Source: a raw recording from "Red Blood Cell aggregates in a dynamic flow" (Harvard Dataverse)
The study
The authors developed an automatic method to detect aggregates of human red blood cells in microfluidic flow. Cells in their own plasma are sheared by a co-flowing second fluid. The collection covers two samples (#6 at 23 °C, #11 at 37 °C, so sample and temperature are confounded), three hematocrits and five flow rates, one recording each.

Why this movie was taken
It is the condition sample #6, 10% hematocrit, 10 µL/hr, 23 °C, listed shear rate 5.7/s. Transmitted light, 20X, cropped to the blood layer (entraining fluid above, wall below; inferred). Flow is right to left (inferred). Only the processed video exists: colour is a detection overlay, not a stain or identity, coding detected size in each frame (blue small, green medium, red large; order inferred, limits unknown). Small black circles appear to mark centroids. Touching or overlapping cells can be tinted as one object, so a colour change need not mean binding or break-up. Motionless specks are probably dirt. 60 frames, 0.125 s apart, 0 to 7.4 s, subsampled from 160 frames/s; about 0.54 µm/pixel (inferred). Time since flow onset is unknown; no stimulus is recorded.

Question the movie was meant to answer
What sizes of cell groups are detected in the flowing layer under this condition, and how do they move and change over time?

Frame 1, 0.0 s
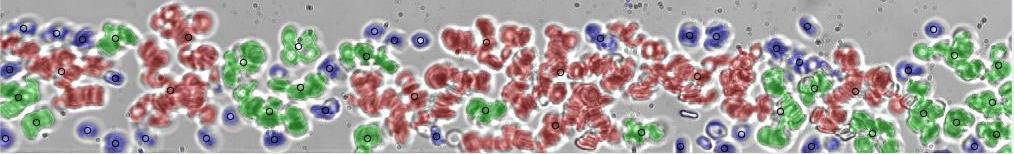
Human red cells are flowing in their own plasma along a wall, dragged by a faster fluid on their other side, and they already form a heavily clustered suspension. Red cells are flexible, biconcave discs without nuclei. From other work, plasma proteins, chiefly fibrinogen, make them adhere reversibly face to face as rouleaux, by bridging between membranes or by depletion from the gap; the mechanism is still debated. Negative surface charge opposes this contact, and shear pulls groups apart while also bringing cells into collision. At the listed 5.7/s, shear is low enough that aggregates would be expected to survive, so the recording probes the balance between joining and separation.

At this moment, single cells, small groups and large clusters coexist. The largest detected groups fill much of the layer's depth in its middle stretch, and some contain banded, stack-like segments consistent with short rouleaux, joined into irregular, branched masses. Single cells lie mostly near the wall and the border with the entraining fluid, while open plasma separates some clusters, so the cells are unevenly distributed. In the close-up, a few cells press together in compact groups. One frame cannot separate adhesion from crowding or overlap; cells that travel and turn together would support adhesion.

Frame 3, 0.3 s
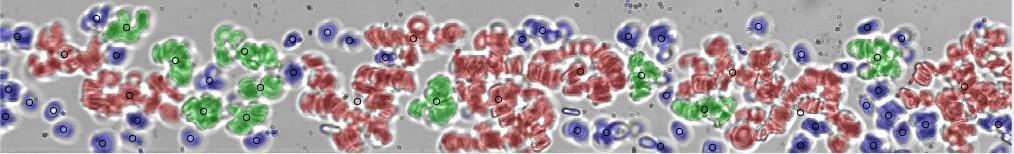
Shear is rearranging the suspension: cells at the wall creep while those farther into the layer sweep past them. A row of single cells at the wall advances downstream at roughly 30 µm/s, keeping its spacing, whereas a cloverleaf group near the entraining fluid first moves at about 150 µm/s. Speed is not a simple function of distance from the wall, probably because cells also lie at different depths.

The cloverleaf keeps its four-lobed form over the first 0.125 s, which favours adhesion. By contrast, the tall downstream group spanning much of the layer seems to separate, as its middle cells overtake those nearer the wall. That suggests crowding, overlap or weak contacts between smaller units that hold together better. Banded stacks like rouleaux persist in the suspension, so this shear does not disperse every aggregate. The close-up shows different cells passing through, so its new banded stack is not evidence of assembly there.

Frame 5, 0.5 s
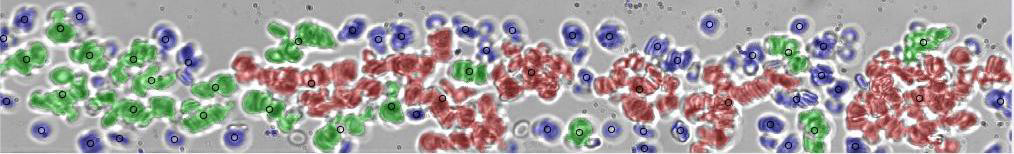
Shear is stretching and remodelling the larger groups, acting mainly on the weak joints between stacks rather than dispersing them cell by cell. In a tall mid-layer group, the upper stacks advance about 40 µm while the row at the wall advances only about 10 µm. This draws the group into a slanted, downstream-leaning mass and strengthens the earlier view that such masses are loosely linked or merely overlapping.

Just upstream, a curved, rouleau-like chain travels at roughly 100 µm/s and appears to fold from an open arch into a compact clump, while a short banded stack at its leading end seems to pull ahead. Weaker contacts probably act as hinges while face-to-face contacts hold, though tumbling out of the image plane could also close the arch.

Farther downstream, more medium groups are detected as narrow plasma gaps open, but small changes in contact can switch the detector's grouping, so net disaggregation is not established. Single wall cells still creep at about 30 µm/s.

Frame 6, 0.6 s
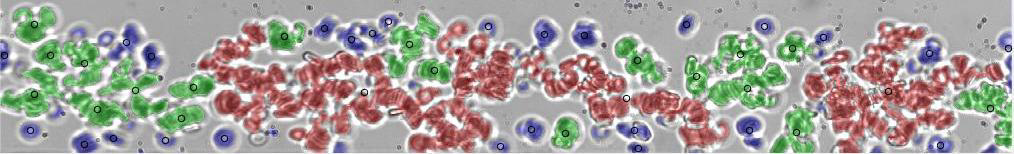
Faster, deeper cells are catching up with slower neighbours, so clusters that were separate now abut into longer masses, while other joints open. In the middle stretch, three large detected groups and several medium ones become one connected object. Its constituents travel less than a few cell widths and keep plasma pockets between them, so this is probably closing gaps or overlap rather than new adhesion. The reverse appears farther upstream: a tall group's leading part joins the cluster ahead, while its trailing part is now detected with medium groups, an exchange of neighbours without clear dispersal into single cells.

At the downstream end, a compact lobed group travels at about 110 µm/s as a unit, favouring adhesion within it. Single cells near the entraining fluid move at about 95–150 µm/s, whereas most near-wall singles move at roughly 25–70 µm/s; the earlier figure of 30 µm/s therefore understates their range. This continuing speed difference can bring groups together as well as shear them apart.

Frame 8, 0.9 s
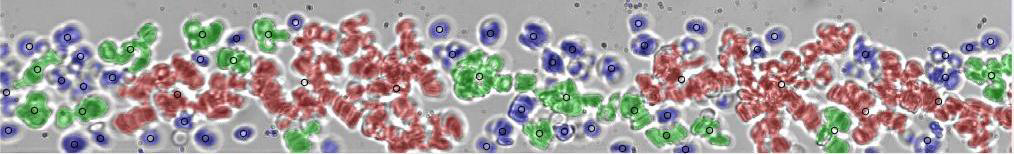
Shear keeps changing which aggregates touch. The connected mass formed by 0.6 s separates into several large parts within 0.125 s, then regroups as two or three by 0.9 s while its banded stacks persist. This supports the earlier reading of gap closure or overlap over lasting adhesion. Near the wall, a slow single cell is briefly counted with a faster group passing it, then stands alone again, so contact without binding can also change detected size.

Just upstream, the loose chain stretches and becomes a line of medium groups with plasma gaps. Its deeper pieces advance at roughly 120–140 µm/s while one nearer the wall moves at about 70–90 µm/s, so shear probably opened its weakest joints. Behind it, three medium groups close into one large object travelling at about 120 µm/s; it stays together in detection, but whether its cells have bound is unclear. Joining and separation therefore coexist, without clear net dispersal.

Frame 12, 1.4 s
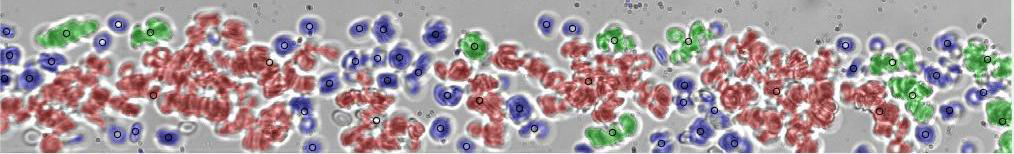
Aggregates are exchanging parts: stacks and compact groups hold together while shear makes and breaks the links between them. By 1.0 s the masses upstream of the middle form one connected object about 205 µm long, the longest so far, arching over plasma. By 1.1 s it has divided into several large and medium parts, and at 1.4 s a gap holding single cells still separates the two main ones, so this looks like real, though partial, separation rather than detector flicker.

Farther downstream, a slanted chain appears to lose its deeper end. That short stack runs ahead at about 150 µm/s as a small detection, while the wall-side remainder moves at roughly 100–140 µm/s. "Small" may therefore include a few bound cells.

Joining continues too. A ring of cells travelling at about 110 µm/s becomes counted with the large downstream mass yet keeps its open shape at first, so contact probably precedes any firm adhesion. An elongated group near the entraining fluid stays intact at about 140 µm/s, which favours internal binding.

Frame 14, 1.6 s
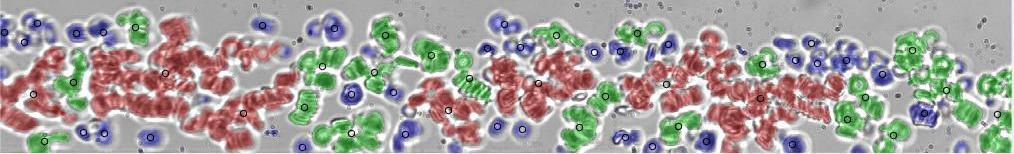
Shear is peeling faster pieces away from slower neighbours, and some pieces end up attached to a different group. Behind the large downstream mass, a large group splits along the flow: its deeper row runs at about 140 µm/s while its wall-side row manages about 60–70 µm/s and remains as a medium group. The deeper row catches the tail of the mass ahead and is counted with it, then by 1.6 s a banded stack at its trailing end stands alone, still banded. Face-to-face contacts therefore seem to outlast the links between stacks.

On the entraining-fluid side, a lobed piece leaves the same downstream mass at about 150 µm/s, against 125 µm/s for the stack beside it, and the gap widens, so this separation looks real. Farther upstream, a large mass breaks into medium detections at 1.5 s but regroups by 1.6 s, more like narrow gaps opening and closing. Turnover continues without clear net dispersal.

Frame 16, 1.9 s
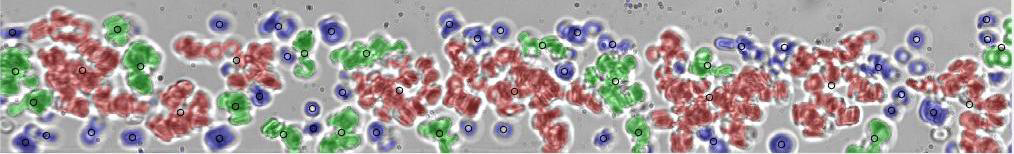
Shear is sorting one downstream aggregate by speed: its faster part compacts and moves on, leaving slower cells at the wall. At 1.6 s this aggregate is a slanted chain with a block of cells at the wall beneath it. By 1.9 s the main part has advanced at about 130 µm/s into a rounded, lobed cluster, while the block creeps at roughly 30–40 µm/s and is detected alone. That block was therefore probably only overlapping or weakly attached. The chain's deeper trailing end also appears to pass to a banded stack behind it, another exchange of parts.

Just downstream, the tail of the largest mass comes away as a medium group with plasma around it, so its links probably yielded before the contacts within the piece.

Farther upstream, medium groups close into a large one, again probably by contact first. Joining still accompanies separation, without clear net dispersal. The close-up shows passing cells, so its changing stacks do not show assembly or breakdown in place.

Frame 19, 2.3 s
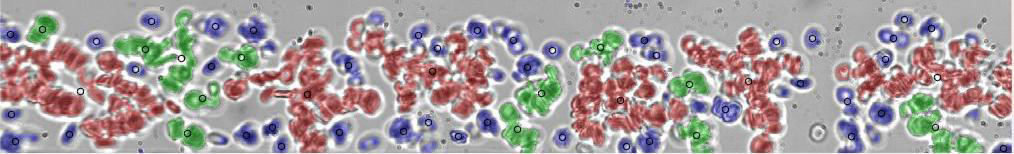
Wall drag is trimming large aggregates: their deeper parts are carried on while wall-side ends lag and come off. The central mass trails a stub toward the wall that moves at roughly 50 µm/s and, by 2.3 s, is detected as a separate medium group. The next mass upstream advances at about 120 µm/s and rounds up, still with banded stacks, while its trailing wall-side cells, at about 60 µm/s, are left behind. Weak links between units, rather than face-to-face contacts, are probably what yield.

The same speed difference also brings groups together. The cluster that shed its wall block by 1.9 s overruns a slow cell ahead of it at the wall and is counted with it, probably through contact or overlap. At 2.1 s the same cluster is also counted with the faster elongated group above, and by 2.3 s with the mass ahead instead, another exchange of partners. A compact group near the entraining fluid holds together at about 105 µm/s. Trimming and regrouping still coexist, without clear net dispersal.

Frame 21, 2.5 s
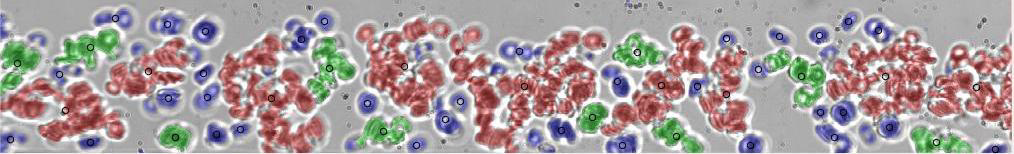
Shear is now cutting large aggregates at both ends: fast pieces pull off the leading side while slow wall-side cells drop off behind. A T-shaped mass upstream shows both. Its leading arm comes away by 2.4 s and at 2.5 s remains a separate, more compact medium group with plasma around it. The body follows at about 130 µm/s, while the cell at its foot, moving at only about 30 µm/s along the wall, is left alone. Persistence over two frames favours real separation of a weak or merely overlapping link.

The mass near the middle likewise sheds an upper lobe, then a lobed column from its leading side. Farther downstream, a chain extending ahead of another mass detaches; by 2.5 s some of its cells are counted with neighbouring medium groups as one large object, while others stand alone. This again suggests exchange of parts, with contact not proof of binding. Elsewhere a mass catches a slower block ahead, so large groups are still replenished.

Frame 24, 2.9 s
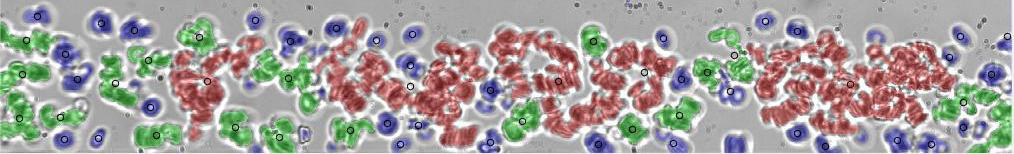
Shear strips one downstream aggregate at both its leading and wall-side ends, while that aggregate takes up cells from the group behind. A lobed piece leaves its leading side at about 145 µm/s, and the widening plasma gap (now roughly 20 µm) supports real separation. At the wall, two blocks lagging at roughly 35–70 µm/s come off as the body passes at about 105 µm/s. The lobed column shed earlier by the next mass upstream stays counted with this body for three frames, so it has apparently changed partners, although binding is unproven.

In the middle stretch, a mass overtakes its own banded wall stack, which creeps at about 45 µm/s, still banded. A neighbouring wall block is counted with a passing mass once, then stands alone again: contact without lasting adhesion. Another large group divides into medium pieces, some of which regroup into an open ring by 2.9 s.

Farther upstream, two masses now touch as one object about 110 µm long, so large groups are still replenished as others divide.

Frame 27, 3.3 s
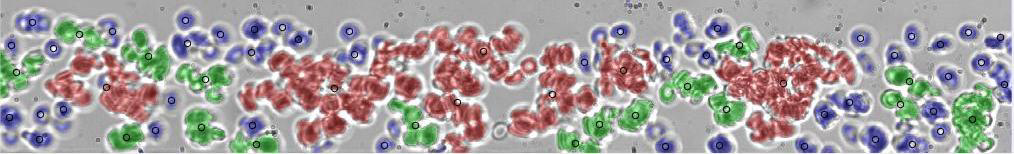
Shear is now packing one aggregate together while pulling another apart. The two upstream masses that had just met shorten unevenly: from about 115 to 80 µm at 3.0 s, back to about 100 µm at 3.1 s when cells just ahead are counted with them, then about 75 µm at 3.3 s. The rounded trailing lobe advances at roughly 150 µm/s over slower wall-side parts. Some of this packing is probably overlap in depth, and some of the length is lost as pieces leave. A banded wall-side block comes off, moving at about 85 µm/s, and stays separate for three frames, still banded. Loose cells just ahead switch between large and medium detections before gathering into a compact large group, so binding there is unproven.

The open ring in the middle stretch does not last: its deeper arc runs forward at about 120 µm/s toward the arch ahead, while its banded wall-side row creeps at about 50 µm/s. The ring was probably weakly linked stacks. Downstream, a wall block at about 45 µm/s is counted once with a passing mass, then stands alone. Deeper lobes of that mass also come apart. Partner exchange continues without clear net dispersal.

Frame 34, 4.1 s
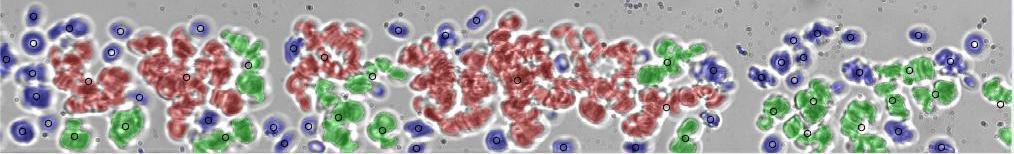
Unequal speed is again building a very long aggregate, although much of the joining still looks like contact. The mass packed at 3.3 s travels at roughly 155 µm/s, catches the compact group ahead (about 105 µm/s), and by 3.9 s is counted with it, reaching about 175 µm long at 4.0 s, a little short of the object seen at 1.0 s. The mass does not stay packed: it lengthens from about 75 to 110 µm by 3.6 s as cells ahead are counted with it, and its slower wall-side chain then trails behind; this trailing part is counted separately by 4.1 s. A wall cell creeping at about 20 µm/s stays single as the mass sweeps over it, so passing close, perhaps at another depth, need not cause capture.

Division balances this. The long downstream mass loses its trailing part by 3.8 s, and the plasma gap persists to 4.1 s, favouring real separation. Farther upstream, cells gather into a large group at 3.5 s but break into medium groups by 4.0 s, suggesting weak links between units.

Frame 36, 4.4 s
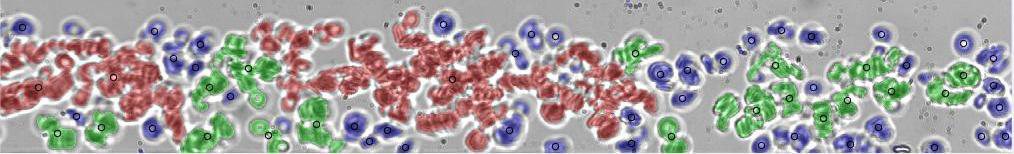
Unequal speed again links neighbouring units into the longest aggregate so far, about 215 µm at 4.4 s. The middle mass advances at roughly 120–140 µm/s and catches trailing cells of the group ahead. Its own trailing part breaks into medium groups at 4.3 s but is counted with it again by 4.4 s, so narrow gaps closing, more than new adhesion, probably account for the record length. A banded stack on its wall side lags at about 60 µm/s, still banded and still counted with it.

Two wall blocks, creeping at about 45 and 65 µm/s, are each counted once with a passing mass and then stand alone, supporting overlap or contact without capture. Farther downstream, a rounded trailing piece comes off at about 90 µm/s while its mass leads at roughly 150 µm/s.

An isolated cell near the entraining fluid moves at only about 25 µm/s, so the earlier 95–150 µm/s does not cover all such cells; it probably lies close to the channel's floor or ceiling.

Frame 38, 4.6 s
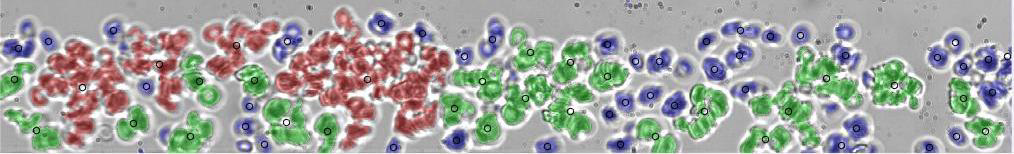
The longest aggregate lasts barely longer than the contacts that made it. Within 0.25 s the mass of about 215 µm divides into a large core and separate pieces at both ends, which supports the view that narrow gaps closing, more than new adhesion, produced its length. The core moves at about 140 µm/s, while cells on the wall side of its trailing part manage only about 70–85 µm/s, so the link between them opens. The rest of that trailing part is then detected as several closely packed medium groups, not scattered single cells.

In the close-up, one lobed piece shed at the core's trailing edge stays compact at about 75 µm/s as plasma opens around it, so its internal contacts probably outlast its outer ones. The banded wall-side stack lags at about 60 µm/s, still banded and still counted with the core.

Farther upstream, neighbouring medium groups count as large only at 4.5 s, whereas a rounded cluster behind them travels as a unit at about 125 µm/s, favouring adhesion.

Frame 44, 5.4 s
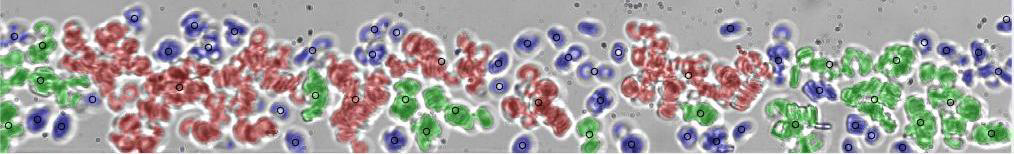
Unequal speed briefly links almost the whole downstream half of the suspension, while face-to-face contacts outlast several changes of partner. The core regains trailing groups by 4.9 s, reaching about 160 µm, and loses them at 5.0 s. At 5.1 s it is counted both with the group behind and with the mass ahead, about 250 µm in all, the longest aggregate so far. By 5.3 s the group behind is separate again, while the core and the mass ahead remain together to 5.4 s. A link this brief looks more like closing gaps than new adhesion. A wall group creeping at about 37 µm/s stays separate beneath it until counted with it at 5.4 s, probably through overlap or contact.

Upstream, a banded stack, probably a rouleau, travels at about 150 µm/s and stays banded for 0.6 s. It is counted first with a medium piece, then with the large group behind, then with medium neighbours, and finally with the group ahead. The rounded cluster noted at 4.6 s likewise catches the cells ahead of it and stays counted with them from 4.9 to 5.4 s, so this joining may be more than brief contact, although binding is unproven.

In the close-up, a medium wall group resolves into two separate single cells, so some medium detections are merely touching pairs.

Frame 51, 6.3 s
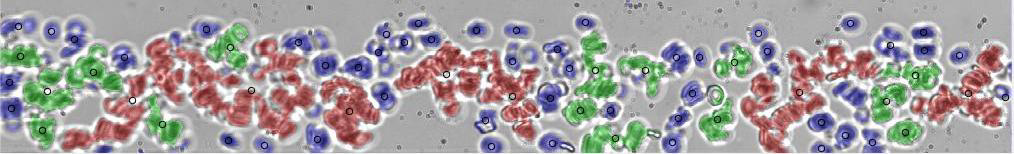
Large aggregates are again being taken apart at the links between faster and slower layers, and their slow remnants are handed to the groups that follow. The core has run downstream in pieces, but a block of cells at the wall beneath it creeps at only about 30 µm/s. By 6.3 s this block appears linked through a slanted arm to the mass behind, probably by contact first.

In the middle stretch, a curved, banded mass led at roughly 135 µm/s stretches into a slanted chain that takes in wall-side stacks by 5.8 s. By 6.1 s it lies in several pieces: the leading ones are counted together again at 6.3 s, while the wall-side ones trail as medium groups. Single wall cells beneath it creep at about 20 µm/s without being captured.

A compact cluster travelling at about 115 µm/s alternates between medium and large detections yet seems to stay together, so a size change alone need not mean break-up. Upstream, medium groups close into a large open arch, replenishing what is lost.

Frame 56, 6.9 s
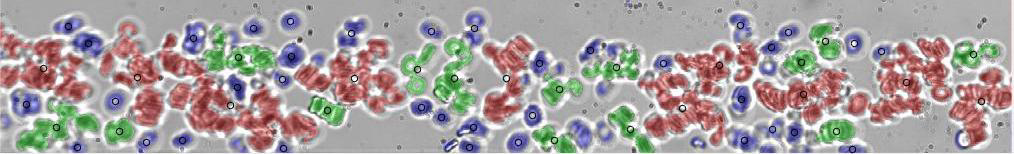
Shear undoes the link between the slow wall block and the mass passing over it almost at once. From 6.4 s the block is detected separately, creeping at about 40 µm/s, so the handover suggested at 6.3 s was probably only contact or overlap.

Another transfer is also intermittent. The compact cluster meets a banded trailing piece of the mass ahead and is counted with it at 6.5 and 6.6 s, separately at 6.8 s, and together again at 6.9 s, although the two stay side by side. A second banded stack, lagging at about 75 µm/s, comes off the mass ahead, is detected alone by 6.8 s, then is counted with small groups on its deeper side at 6.9 s, not with the cluster behind it. Both stacks stay banded throughout, so their internal contacts seem stronger than their outer links.

Upstream, the open arch sheds its slow wall-side foot by 6.5 s. The neighbouring groups are detected as medium pieces at 6.6 s but large again from 6.8 s, while a slanted, rouleau-like stack persists, favouring narrow gaps opening and closing. In the close-up, a small detection appears to be two cells turning together.

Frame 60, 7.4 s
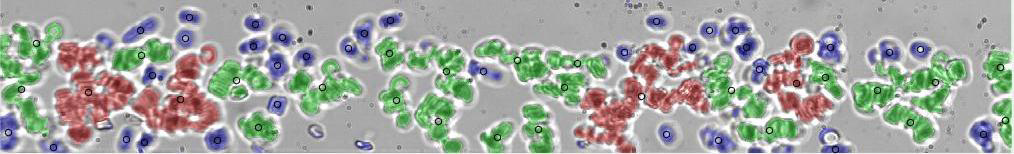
Several large aggregates come apart at their weak joints, and the recording ends with fewer large detections (about four, against ten at 6.9 s) and more medium ones. In the middle stretch, a curved, banded mass divides at 7.0 s and stays divided for four frames: its deeper part runs at about 135 µm/s and its wall-side part at about 70 µm/s, so shear probably opened it and the separation looks real. The compact downstream cluster, now counted with the stack ahead of it, forms one object about 95–115 µm long from 7.0 to 7.3 s and divides in two at 7.4 s. Upstream, two masses meet as one object about 113 µm long at 7.3 s; at 7.4 s their adjoining parts are still counted together, but the leading arm and trailing cells are not. Many medium pieces still lie side by side, and groups enter and leave the view, so lasting net dispersal is not established.

Near the downstream end, a single cell travels at about 150 µm/s into a plasma pocket between the parts of a mass, slows to about 110 µm/s, and remains detected alone. A wall group creeping at about 40–55 µm/s is counted with that mass once, then released. A rouleau-like stack leading the compact cluster remains banded as its neighbours change.

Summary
Human red cells in plasma, dragged by a faster co-flowing fluid, form a network of small, durable units joined by weak links. Cells near the wall creep at about 20–70 µm/s, while many deeper ones travel at 100–155 µm/s. This difference both brings groups together and pulls them apart. Mean speed rises mostly within about 40 µm of the wall, by roughly 2/s in projection, less than the listed 5.7/s. Groups were already clustered at 0.0 s. Through 1.4 and 2.5 s, masses abutted, split, shed slow wall-side blocks and exchanged parts. The longest detected masses, about 205 µm at 1.0 s, 215 µm at 4.4 s and 250 µm at 5.1 s, each divided within 0.25 s, so closing gaps probably explain their length better than new adhesion. Banded stacks, probably rouleaux, stayed banded through several partner changes, including one followed for 0.6 s to 5.4 s. From other work, plasma proteins promote such face-to-face contact. The share of detected cell area in large groups swung between about 30% (6.6 and 7.4 s) and 64% (5.0 s). Averaged over 1.25 s periods, it drifted from about 55% early to 43% at the end, while fewer cells were in view. New material was arriving throughout, so this is turnover with a modest decline, not established dispersal of the same aggregates.

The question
Partly answered. Single cells, medium groups and large masses coexist throughout, and large detections run from about 35 to 250 µm long. They move at different speeds, deform, join and divide on timescales of about 0.1–0.5 s. Frames at 0.0 and 1.4 s show abundant large groups; 4.6 and 7.4 s show few large and many medium ones. Persistent gaps at 1.4, 3.8–4.1 and 7.0–7.4 s support some real separations. However, detected size mixes binding, contact and overlap: wall blocks were often counted with a passing mass once, then released, and the published set-up, a channel 60 µm deep, reports overlap of aggregates in different planes [PMC6053157]. Cells also enter and leave the view, and this is one recording without a matched comparison, so neither true aggregate sizes nor a shear effect can be established.

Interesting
1. Banded stacks outlast the links between them. A larger contact area may help, but pulling work on cell pairs in plasma found that separation force falls as contact area rises, perhaps because cross-bridges migrate and gather [PMC9763627]; the direction of loading may matter instead. Fairly confident of the pattern, not of the cause. Test: track stacks at the full 160 frames/s while varying shear and fibrinogen, with a non-aggregating buffer control.

2. Slow wall cells are overrun without capture (4.1 and 6.3 s). Contact may be too brief for adhesion, or they may lie at another depth. Low confidence in either. Test: image in three dimensions, measuring separation and contact time against capture.

3. Single cells and other small detections lie mainly at the layer's margins: they make up nearly half the detected cell area beside the wall and over half at the entraining-fluid border, but only about a tenth in the interior, where large masses dominate. Shear may erode groups near the wall, or aggregates may migrate inward. The entraining fluid in the published set-up is saline [PMC6053157], so diluted plasma protein could weaken adhesion at that border; inlet history could also explain it. Good confidence in the pattern, low in the cause. Test: map group size across the layer at several distances from the inlet, with and without aggregation, and with plasma as the entraining fluid.

